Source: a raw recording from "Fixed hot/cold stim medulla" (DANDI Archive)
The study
The authors image live larval zebrafish by two-photon microscopy while the water flowing past them is warmed and cooled, to ask how neurons of the medulla represent hot and cold. Optical planes are recorded one after another, each during its own run of the same sequence of about 18 min.

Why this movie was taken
It is one plane (index 7) of many, from fish 73 (6 days old, nac -/-; Elavl3-H2B:GCaMP6s), not chosen for what it shows. The single grey panel shows GCaMP6s in neuronal nuclei: each small spot is a nucleus, brighter when its neuron is active. The plane is aimed at the medulla but may include neighbouring regions. Clip 0-1068 s, 171 frames, each a 6.3 s average, so faster events are blurred; 0.893 µm pixels, 1.3 px smoothing, fixed contrast, no motion or bleaching correction. Speckle is photon noise; focus may drift; the view may be rotated or mirrored. Approximate water temperature: 25 °C at start; cooling 36-85 s to 20; warming in steps (85-110, 142-165, 200-223 s) to 32; cooling 325-420 s to 20, then about 19 until 501 s; warming 501-550 s to 24 and 630-668 s to 30; cooling 738-927 s to 20; warming 974-1016 s to 27; brief cooling, then warming from 1055 s.

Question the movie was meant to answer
Does fluorescence of nuclei in this plane change with water temperature, and if so where and when?

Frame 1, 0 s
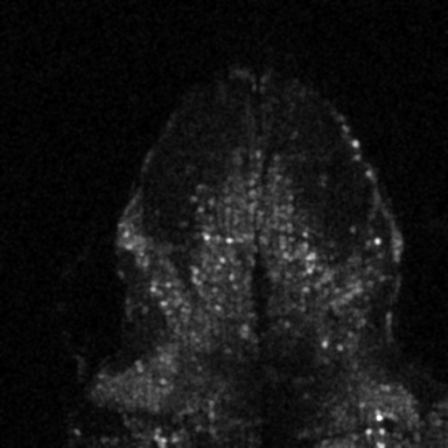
The larva's brain senses water temperature through peripheral neurons: in other zebrafish work, trigeminal endings in the skin of the head carry heat signals into the hindbrain, where neurons transform them into level- and change-related responses that drive swimming and turning. This experiment asks how medullary neurons represent warming and cooling. When a neuron spikes, calcium enters the cell and reaches its nucleus, where GCaMP6s brightens; this nuclear signal lags and outlasts firing by seconds, so it reports sustained activity better than single bursts.

The plane cuts both halves of the brain on either side of a midline, which opens into a dark, probably ventricular, gap. Neuronal nuclei pack columns beside the midline and oblique lateral bands, while the dark flanks of the tapering end are probably neuropil, where axons and dendrites meet but nuclei are sparse. That end is probably the caudal medulla, with more rostral tissue at the broad end, though orientation is uncertain.

At about 25 °C, before the first cooling, most nuclei are dim and a scattered minority are bright, including several in the paramedian columns and lateral bands. These may be spontaneously active or simply express more indicator; one frame cannot separate the two, nor show any temperature tuning.

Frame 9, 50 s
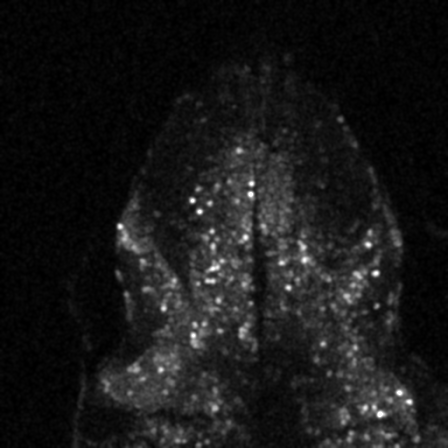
Early in the first cooling, about 14 s after the water began to fall from 25 °C, more neurons are active than before. By 44-50 s, small groups of nuclei beside the midline gap and farther laterally on one side brighten together, along with nuclei in the opposite oblique band. Cold-activated input relayed into the hindbrain could recruit these neurons, but some of the increase was already under way by 31 s, at constant temperature, so spontaneous or locomotor-related activity remains an alternative.

Individual cells show this ongoing activity. Two nuclei at the edge of the lateral neuropil flared at 6 s, dimmed, then brightened again at 50 s, while a paramedian pair bright at 25-31 s faded as cooling began. The response is therefore selective and mixed. The first frame probably sampled a slightly different depth, since tissue outlines change by 6 s, making its cell-by-cell comparison unreliable. Recurrence in later coolings would support cold tuning.

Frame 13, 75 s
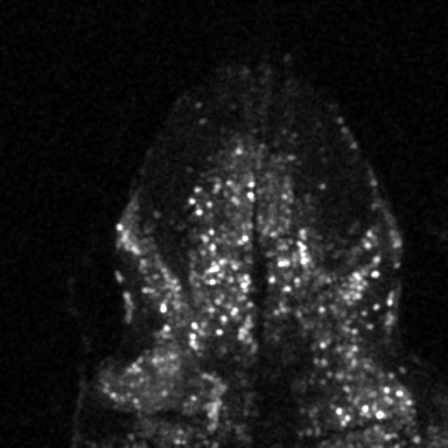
As the water nears 20 °C, neurons on both sides of the hindbrain keep gaining nuclear GCaMP6s signal. Most join gradually, consistent with nuclear calcium accumulating during continued firing. Several paramedian nuclei emerge by 63 s and are brighter at 69-75 s, while a lateral row and the opposite oblique band strengthen more steadily. Cells already bright at 50 s, including the pair beside the midline, mostly stay bright. This spread fits growing cold-driven input, either to neurons that report temperature level or to ones that follow the ongoing fall; the coming reversal at 85 s should help separate these.

Not all the gain need be neural. Elongated profiles along the brain's lateral edges also brighten, and a curved band of tissue appears in the broad end as a row of nuclei beyond it weakens, so the plane has probably drifted slightly in depth. Cold may also slow calcium clearance. Uneven brightening among neighbouring, stably placed nuclei argues that neither explains everything.

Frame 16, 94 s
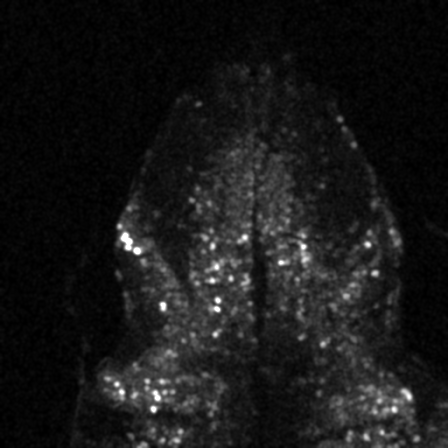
As the water turns from cooling to warming at 85 s, activity shifts from one set of hindbrain neurons to another. Many paramedian and oblique-band nuclei that gained GCaMP6s signal during cooling hold until 82 s, then fade by 88 s and further by 94 s, when fewer than half of those active through 69-82 s remain. Water has warmed only to about 22 °C, so these neurons may follow falling temperature, fire only near the cold extreme, or be inhibited by warming; the reversal alone does not separate these, and release from cold may also speed calcium clearance.

Meanwhile, a compact cluster at the outer tip of one oblique band becomes very bright. One of its cells had been rising since 63-82 s and another was bright throughout, so warming is a plausible trigger for the rest but not a proven one; swimming could also recruit them. The close paramedian pair that was bright at 25-31 s and faded during cooling also returns, rising from 82 s to strong signal at 94 s, while a pair beside the lateral neuropil stays bright.

The curved band and edge profiles that appeared during cooling now fade, so a depth shift probably reversed. This weakens the cooling-driven reading of the gains at 75 s and makes new nuclei in the broad end uncertain.

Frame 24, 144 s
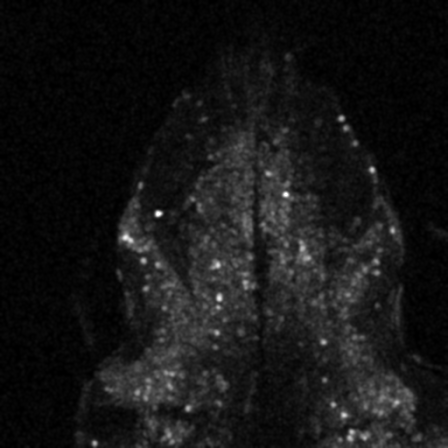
Most neurons recruited during cooling fall quiet as the water warms, and activity stays sparse once the temperature holds after 110 s. Paramedian and broad-end nuclei lose GCaMP6s signal by 101 s and further by 113 s, as does the pair beside the lateral neuropil. The tip cluster splits: its inner cells stay bright through warming, then dim from 119 s and are weak by 126 s, whereas one outer cell stays bright to 144 s at constant temperature. Rising temperature could drive the inner cells, but a single bout of swimming-related activity could look similar. The close paramedian pair behaves like the inner cells, staying bright until 113-119 s and dimming by 126-132 s, but it brightens again by 144 s. The step that began at 142 s is too recent to judge here.

Several caudal paramedian neurons on one side flare together at 107-113 s, late in the warming. Most fade over the next 10-20 s, while one is bright again at 144 s, so their activity is not simply locked to warming. A lone nucleus in the lateral neuropil appears by 119-126 s and persists.

Tissue outlines change again, notably in the broad end, so depth drift probably removes some nuclei and may have exposed this one.

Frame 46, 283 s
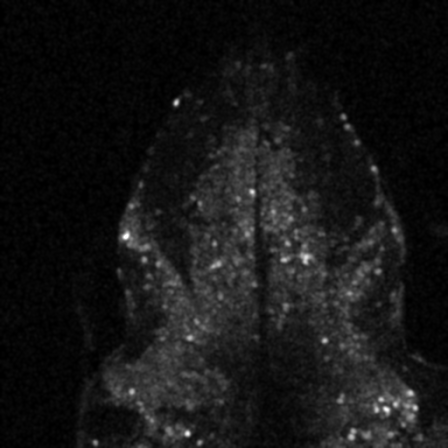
The final warming toward 32 °C recruits far more of the hindbrain than the previous step, in two pulses. At 170 s, just after that step, the paramedian columns are quiet and the cluster at the oblique band's tip has dimmed, weakening the idea that it simply follows rising temperature. At 214-220 s, with the water near 31 °C, many nuclei in both paramedian columns, more of them opposite the tip cluster and especially caudally, brighten with a tip cell and a group beside the opposite band. Most drop out by 226 s, yet about a third flare again at 232-239 s, before the burst ends by 245 s in water that stays hot. A threshold crossing followed by adaptation would not by itself give a second pulse, so repeated escape-like swimming bouts are at least as likely, though behaviour was not recorded. Outlines shift then, so some nuclei may be newly in plane.

The lone lateral-neuropil nucleus, bright at 163-201 s, is lost by 214 s, either silenced by heat or moved out of plane. Other neurons persist through 283 s: a tip cell, a paramedian group and a lateral broad-end cluster, which could encode heat level. A separate group at the inner base of the tip cluster's band flares at 245-258 s and subsides, so activity also changes at constant temperature. The coming cooling will test the persistent cells.

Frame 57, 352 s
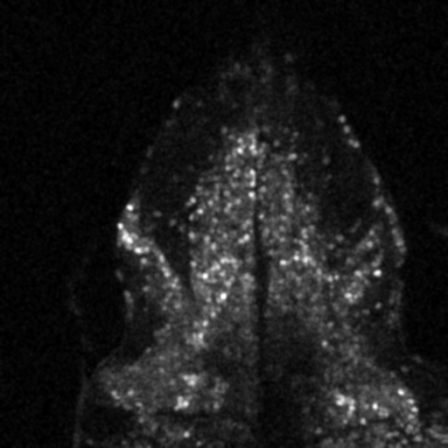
Falling temperature is now followed by the broadest recruitment so far, and it comes in two pulses. Nuclear GCaMP6s changes little overall during the hot hold, apart from scattered flickers, and is still sparse at 327 s, just after cooling began. At 339 s many nuclei brighten together along the paramedian column on the tip cluster's side, including its caudal end, with an oblique row nearer the broad end. Many dim at 346 s, then a larger pulse at 352 s adds the other column and both oblique bands; the tip cluster's side still has more than twice as many responding paramedian nuclei. The water is only about 29 °C at the first pulse and 28 °C at the second, warmer than at the start, so absolute cold cannot be the trigger; a drop from recent heat could be. Such abrupt, repeated and one-sided pulses would also fit cooling-evoked swimming or turning bouts. Turning is linked to lateralised hindbrain activity in other work [PMC4841782].

The persistent tip cells and paramedian group do not switch off; neighbours along the band join them, which weakens a simple heat-level code. Lateral broad-end cells change membership, but outlines shift there, so depth drift may contribute. Selective brightening among stable paramedian nuclei argues against drift or slower calcium clearance explaining everything.

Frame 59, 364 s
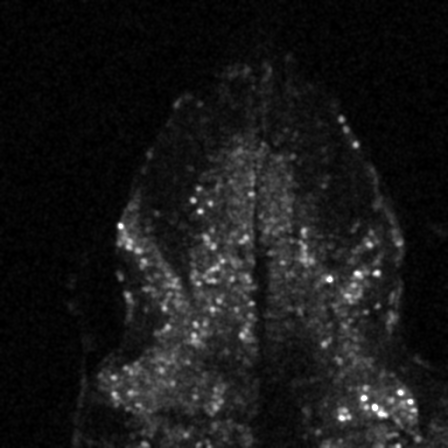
Most of the neurons recruited at 339-352 s fall quiet although the water is still cooling, so the broad response looks transient. Nuclear GCaMP6s drops by 358 s and further by 364 s in both paramedian columns, most clearly caudally; just over a third of the recruited nuclei are still active at 364 s. Because nuclear calcium clears over seconds, firing probably fell soon after 352 s. This fits adaptation to cooling onset or a brief swimming-related response, rather than a signal of ongoing cooling in most of these cells.

A smaller set stays active. Four neurons at the outer edge of one paramedian column, which flared with the burst at 339 s, stand out again at 358 s and hold, as do several in the opposite oblique band. One cell just medial to that band keeps rising while the others fall and becomes very bright at 364 s. These could carry a more sustained cooling signal, if they last.

Depth drift probably contributes: broad-end nuclei change on both sides and new ones appear beside the midline. The caudal columns remain faintly visible, however, so their dimming is not simply tissue leaving the plane.

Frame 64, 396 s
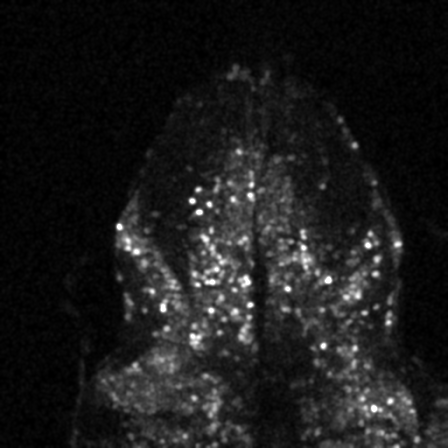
As cooling continues, the hindbrain builds a second, slower response after the brief burst at 339-352 s. Nuclear GCaMP6s recovers from 371 s in many paramedian neurons, more strongly on the tip cluster's side, stays near that level, and steps up again by 396 s, when cells beside the midline gap are clearly brighter. About half of the burst's nuclei are active again at 371 s, so the slow response partly reuses the same cells and partly adds others. The opposite column follows more weakly, with one nucleus emerging at 383 s and holding. The four outer-edge neurons strengthen steadily, and the cell medial to the oblique band stays bright, so both outlast cooling onset. These neurons could follow ongoing cooling, integrate it, or report growing cold as the water falls to roughly 23 °C; the hold after 420 s should separate these.

Slower calcium clearance in the cold may add to the rise, but much of the opposite caudal column stays dim, so activation is selective. Broad-end clusters fade by 377 s as tissue texture changes there, which probably reflects depth drift at least partly.

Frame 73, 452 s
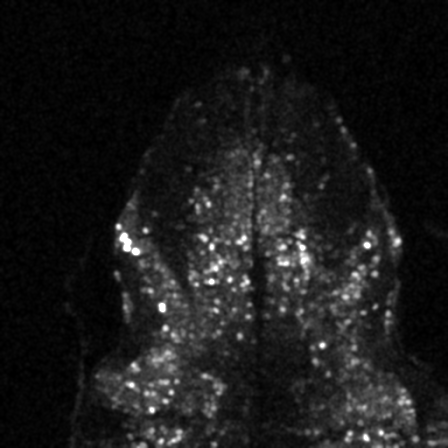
When cooling ends at about 420 s, the hindbrain response separates into neurons that follow the fall and neurons that stay active in steady cold. Three of the four outer-edge neurons are bright through 415 s, begin to drop at 421 s and decline to roughly half signal by 452 s, and caudal cells on that side also fade. The bright cell medial to the oblique band holds through 415-421 s, then falls from 427 s and is nearly silent by 452 s. Both fit a signal of ongoing cooling, with nuclear calcium lagging the end of firing.

Other neurons keep high nuclear GCaMP6s. The fourth outer-edge neuron stays bright, so that group is not uniform. A group in the opposite paramedian column strengthens by 402-415 s and stays bright through 452 s, while many cells in the first column decline gradually. The persistent cells could encode cold level or integrate past cooling.

The cluster at one oblique band's tip also brightens by 402-415 s and holds, which argues against a purely warming-driven role. Slow calcium clearance may prolong signals, and depth drift probably explains some newly visible broad-end nuclei.

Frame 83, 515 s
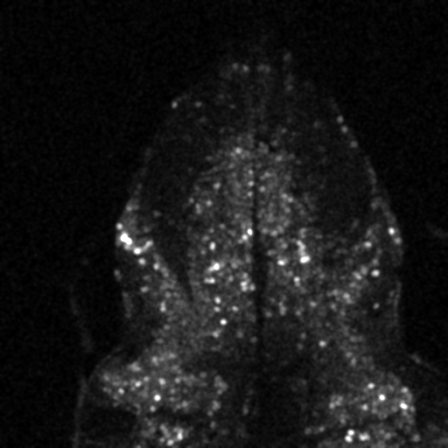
Through the cold hold, with the water steady near 19 °C, a core of hindbrain neurons stays active while others adapt. The paramedian group in the column opposite the stronger cooling response, and several cells across the midline, keep high nuclear GCaMP6s through 503 s. A little under half of the nuclei active at the end of cooling are still active then, more than 80 s later. That is too long for slow calcium clearance alone, so continued firing that reports cold level is more likely. Others decline, including a very bright cell in one oblique band that weakens late in the hold, and the close paramedian pair on the tip cluster's side, which falls silent by 477 s. One paramedian cell instead emerges by 471-484 s and lasts, so late recruitment also occurs at constant temperature.

About 14 s into warming, some cold-active paramedian cells have dimmed by 515 s, while others hold; the water is still only about 20-21 °C. The close pair, silent through the late hold, switches on at 509-515 s, and a cell beside the midline brightens; both may be driven by warming. The pair also returned at the first reversal near 85 s. The tip cluster stays bright across both phases and gained a neighbour before warming, so it tracks neither direction simply. Shifting tissue texture at 515 s suggests depth drift, making broad-end changes uncertain.

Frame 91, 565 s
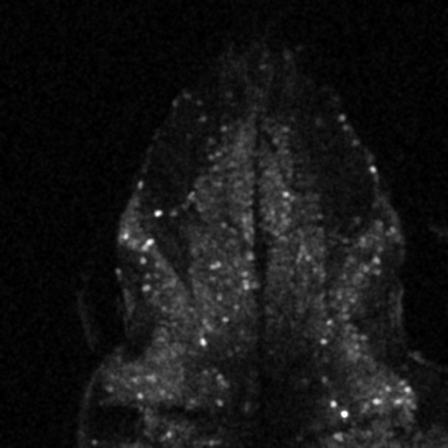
Warming from about 19 to 24 °C quiets the cold-active hindbrain in stages rather than recruiting a broad warm response. In the paramedian column opposite the tip cluster, the brightest nuclei fade between 515 and 534 s, supporting the cold-level reading at 515 s, perhaps with different cut-off temperatures or inhibition by rising temperature. The tip cluster also dims progressively; one inner cell is bright again at 565 s.

A few neurons do the opposite. The close paramedian pair on the cluster's side, silent late in the cold hold, peaks at 521-534 s, holds until 547 s as warming ends, and fades by 559 s. One neuron across the midline is dim until 521 s, bright at 528-547 s and dim again by 553 s. It was dim throughout both previous coolings and became visible during the warmings from 85 and 142 s, which favours a warming-linked signal over chance, though spontaneous firing is possible. After warming ends, the lone lateral-neuropil nucleus and a paramedian one nearer the broad end brighten.

Tissue outlines shift by 559 s, so depth drift probably exaggerates the late losses, especially in the broad end, and may have exposed the new nuclei.

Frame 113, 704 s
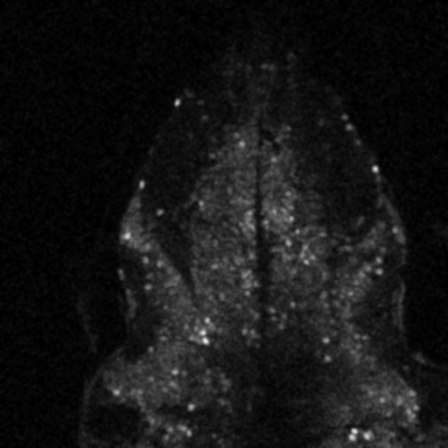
Warming from about 24 to 30 °C evokes two brief, widespread bursts of activity rather than a gradual rise. Through the 24-25 °C hold the hindbrain stays sparse. At 653 s, with the water near 28 °C and still warming, many nuclei in both paramedian columns flare, reaching far caudally, and by 660 s most are quiet again, leaving the tip cells, one paramedian neuron and a small lateral group nearer the broad end. A second burst follows at 678 s, about 10 s after warming ends, with several cells beside the lateral neuropil, and it too has gone by 685-691 s, although the water stays hot. Both bursts are somewhat stronger opposite the tip cluster, and most of their nuclei also fired at 214-220 s, so the same ensemble returns. A single heat threshold fits poorly: the first burst comes near 28 °C, yet the earlier hold near 29 °C evoked none. Heat-triggered swim or escape bouts would produce such repeated pulses.

The lone lateral-neuropil neuron stays bright until 635 s, then fades by 660 s, perhaps silenced by warming. A weak tip cell and a group near the broad end remain active at 704 s. Small depth shifts make individual cells uncertain but cannot easily produce so broad a flash.

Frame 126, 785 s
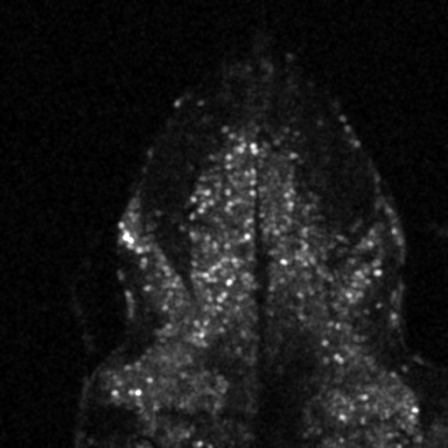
Slow cooling again precedes a sudden, widespread hindbrain response. Nuclear GCaMP6s changes little overall until 773 s; at 779 s, about 40 s after the water began to fall, many nuclei brighten along the paramedian column on the tip cluster's side, including its caudal end, and more join by 785 s. The tip cluster joins, with weaker activity across the midline. Nearly three quarters of these nuclei also fired at 339-352 s, with the same side stronger, and that burst came after a shorter delay under faster cooling. Both began near 28.5-29.5 °C, after a drop of roughly 1.5-2.5 °C from recent heat, whereas the first cooling, from 25 °C, had no such burst. These neurons may therefore need a certain drop, or temperature, rather than cooling onset itself. A cooling-evoked swim could also explain so abrupt a flash.

A group across the midline peaks at 729-741 s, starting before cooling, so it is probably spontaneous. A broad-end paramedian cluster stays active until 773 s and weakens by 785 s, possibly losing heat drive. The lateral-neuropil neuron is visible again from 704-716 to 773 s in warm water, weakening the idea that warming silenced it. Tissue outlines shift at 785 s, so depth drift may explain some losses and newly visible nuclei.

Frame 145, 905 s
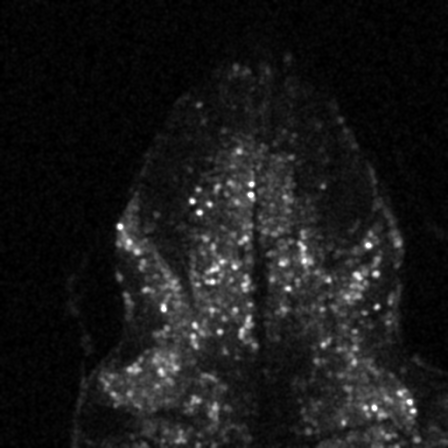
The hindbrain answers this cooling in two phases separated by a lull. The burst at 785 s is the first of three pulses: activity dips at 792 s, then much of the same population flares at 798 s and again at 810 s before dwindling. By 842 s only about a third of the burst's nuclei are active. Such repeated pulses fit swimming bouts better than one adapting response.

A second recruitment then builds. A pair beside the midline appears by 854-867 s, cells along the midline gap nearer the broad end strengthen at 886 s, and by 905 s many neurons on both sides are bright. Three neighbouring planes of this larva, run through the same sequence, had water pausing near 25-26 °C from about 815 to 875 s before cooling resumed. If the pause occurred here too, the lull and the new build-up follow the temperature, and a long integration time need not be invoked.

The cell medial to the oblique band fits this well: it is bright from 792 to 836 s, silent at 848 s and strong again from 886 s. Three outer-edge neurons dip at 842 s and return by 905 s in the same way. Both may report falling temperature. Image displacement changes little across the lull, so drift is unlikely to explain the dip, although it may contribute to newly bright broad-end nuclei at 905 s. The tip cluster weakens by 905 s.

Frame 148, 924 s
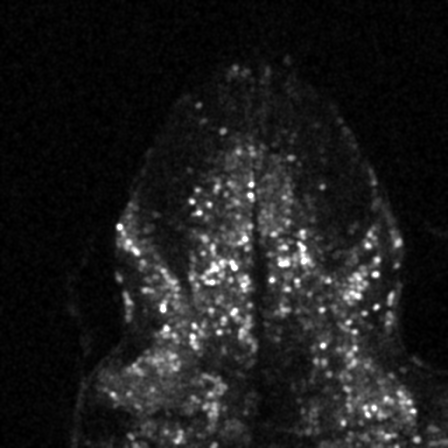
As the slow cooling nears its end, with the water probably near 20 °C, the second, cold-associated recruitment keeps growing on both sides of the hindbrain. Paramedian neurons that were already active gain nuclear GCaMP6s gradually, as expected of calcium accumulating during sustained firing. Others join more abruptly: a cell beside the midline gap by 911 s and one nearer the broad end by 917 s, both holding to 924 s. Such staggered entry could reflect different cold thresholds or integration times. The midline pair stays bright, and the tip cluster does not weaken further.

The four outer-edge neurons stay bright through 924 s, at most slightly below their peak at 911-917 s, and the cell medial to the oblique band also remains active. Both therefore still fit a signal of ongoing cooling.

The curved broad-end band and lateral edge profiles sharpen again, as at 75 s. Depth drift may therefore partly follow temperature and mimic cold tuning, although neighbouring nuclei changing in opposite directions suggests real activity too.

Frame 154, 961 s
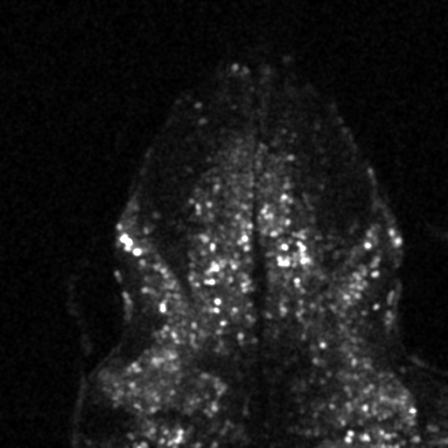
With the slow cooling over at about 927 s and the water holding near 20-19 °C, the hindbrain again separates into neurons that stay active in steady cold and neurons that fall quiet. The paramedian core opposite the tip cluster keeps high nuclear GCaMP6s through 961 s. It did the same in the earlier cold hold, which strengthens the reading that it reports cold level.

The outer-edge neurons hold until 936-942 s, then three fall sharply by 949 s while the fourth declines less, much as after the earlier cooling. The cell medial to the oblique band dims from 942 s and is nearly silent by 955-961 s, again after cooling ends. The midline pair and many cells of the band opposite the tip cluster fade as well, as expected if they need falling temperature or adapt. Other cells join late: the close paramedian pair on the tip cluster's side by 936-942 s, in steady cold, so it does not need warming, and a small group across the midline, caudal to the persistent core, by 949 s. Inner tip cells also strengthen while the outermost one dims, so neighbours there are not equivalent.

The curved broad-end band fades as well, so depth drift probably exaggerates the losses, particularly there, but the stable core shows that much of the paramedian tissue stays in plane.

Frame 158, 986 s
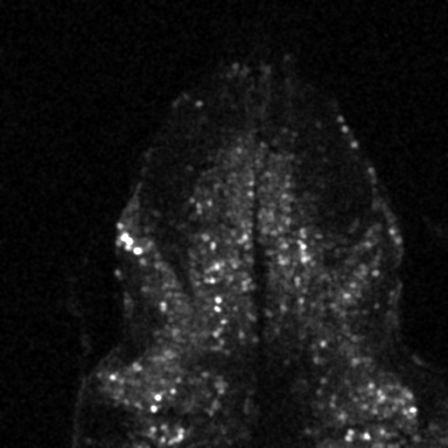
Warming from the cold hold again quiets cold-active hindbrain neurons, within about 12 s. The paramedian core opposite the tip cluster keeps high nuclear GCaMP6s through 974 s, weakens by 980 s and is much dimmer by 986 s, except for a few cells along its outer side. Of the nuclei active through both cold holds, about 40% have dropped out by then. The water has risen only from 19 to about 20.4 °C, so these neurons may stop firing as soon as the coldest range is left, or be inhibited by rising temperature. In the tip cluster's column, many cells also dim, but the close pair stays bright. This roughly repeats the staged loss at 515-559 s.

The tip cluster barely changes, so early warming does not silence it. Broad-end nuclei on its side switch on: one by 974 s, too early to credit to warming, then others by 980-986 s that may be warming-driven.

Oblique-band cells fade along with the lateral edge profiles, while new spots appear on the opposite caudal flank. Depth drift therefore probably exaggerates the losses and may have exposed some broad-end nuclei.

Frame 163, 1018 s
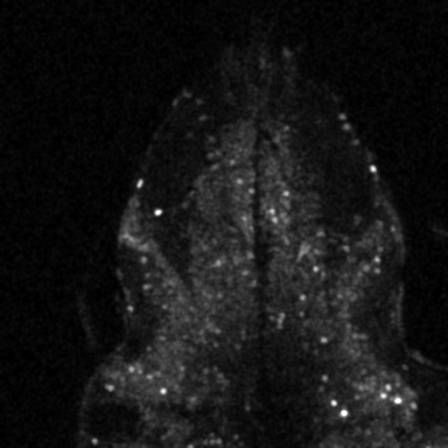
Warming from the cold hold to about 27 °C shuts down most of the remaining cold-associated activity, again in stages. Scattered paramedian neurons fade by 999 s, whereas the close pair in the tip cluster's column holds high nuclear GCaMP6s until 1005 s, weakens by 1011 s and is lost by 1018 s. The tip cluster follows a similar course, its inner cells dimming first. The loss of the cold core resembles 515-559 s and fits neurons with different cut-off temperatures, or inhibition that grows with warming. The pair is less simple: it shut off near the end of warming both times, but earlier it was silent late in the cold hold and lit up with warming, whereas here it was already bright in steady cold. No widespread burst occurs.

The neuron across the midline that fired at 528-547 s is bright again from 993 to 1011 s, but it had begun to rise in the cold hold, so it is not a pure warming signal. A lone lateral-neuropil nucleus, faint at 1011 s, is bright at 1018 s. It has now appeared after several warmings, so it may be warm-tuned. The broad-end nuclei suggested as warming-driven at 986 s mostly fade by 999-1005 s, which weakens that reading; across the midline, a broad-end group peaks around 999 s, then thins to a few bright cells.

Tissue outlines shift progressively, so depth drift that follows temperature could exaggerate the losses and expose the neuropil nucleus.

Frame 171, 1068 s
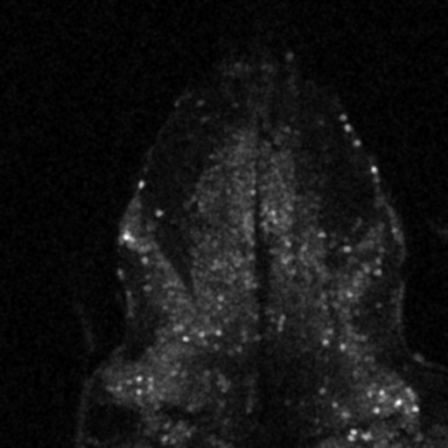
After warming ends near 27 °C, hindbrain activity stays sparse and passes among small groups of neurons, with no widespread burst through the brief cooling or the start of rewarming. At the inner base of the tip cluster's oblique band, several neurons become visible at 1024 s, two become bright at 1030-1049 s, and both are dim by 1062 s. A different row nearby emerges at 1068 s, so local firing is probably partly spontaneous.

The lateral-neuropil nucleus holds high nuclear GCaMP6s until 1049 s and weakens by 1068 s. Loss during renewed warming weakens the warm-tuned reading at 1018 s, although the preceding cooling could have quieted it with a lag. The most persistent cell of the tip cluster, silent since 1018-1024 s, instead returns at 1062-1068 s, shortly after warming resumes. Its bright neighbours of 88-94 s do not rejoin it, so the cluster does not answer warming as a unit; delayed cooling drive remains possible.

Paramedian cells across the midline also dim. Broad-end nuclei change as tissue outlines shift, so depth drift probably contributes there and to the new row.

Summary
Skin thermosensory neurons are known from other zebrafish work to send temperature signals to the hindbrain, where neurons transform them to guide swimming. In this larva, hindbrain neurons responded in several ways, reported by nuclear GCaMP6s with a lag of seconds. Cooling recruited far more neurons than warming. Activity grew on both sides in each cooling (50-82 s, 371-421 s, 880-936 s), and most nuclei active in one cooling were active in the others. In steady cold, a core on both sides stayed active (to 503 s and to 974 s) while other neurons fell quiet. Rewarming silenced most cold-active neurons in stages (509-559 s, 980-1018 s). Abrupt pulses were added to this: early in both later coolings (339 and 352 s; 779-785, 798 and 810 s) and in hot water or strong warming (214-220, 232-239, 653 and 678 s), but not on warming to 24-27 °C or in the 29 °C hold. A few neurons, such as a close paramedian pair, lit up with some warmings but also at other times. Between these events activity was sparse.

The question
Largely answered. Many nuclei change with water temperature, most clearly in the paramedian columns and oblique bands: about half of the most variable nuclei are active in cold water, against about a tenth in warm water, at all three coolings. Three neighbouring planes of the same larva show the same. Depth also follows temperature: in the cold this plane looks more like the next one, which could mimic tuning of single cells, especially in the broad end. Drift alone would not brighten every plane, and neighbouring nuclei change differently, so much of the cold response is probably neural, though cold could also slow calcium clearance. Swimming was not recorded and could drive the pulses.

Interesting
1. Cooling pulses reused the same nuclei (109 of 149 shared) and were stronger on the tip cluster's side, whereas heat pulses were somewhat stronger on the other. Neighbouring planes also pulsed early in cooling, but sometimes at constant temperature too. The pulses may be swims or turns made more likely by temperature change; turning is linked to lateralised hindbrain activity in other work [PMC4841782]. Confidence is moderate for the pattern, low for the cause. Record tail or motor-nerve activity with imaging.

2. One cell medial to an oblique band was bright during both later coolings and fell silent after each ended. It also fell silent in a lull at 848 s, when neighbouring planes' records show the fall in temperature slowing; three outer-edge neurons behaved similarly. These may report falling temperature, in contrast to the cold-level core. Confidence is moderate. Use cooling ramps with inserted pauses, logged for each plane and imaged with depth correction.

3. The cluster at one oblique band's tip was active during warming (94 s) and in cold (402-515 s, 930-1005 s), with no equally strong partner across the midline. It could signal salience or motor state, but tilt or baseline GCaMP6s could explain the asymmetry. Confidence is low. Image both sides in several fish, add non-thermal stimuli, and ablate the cluster to test behaviour.

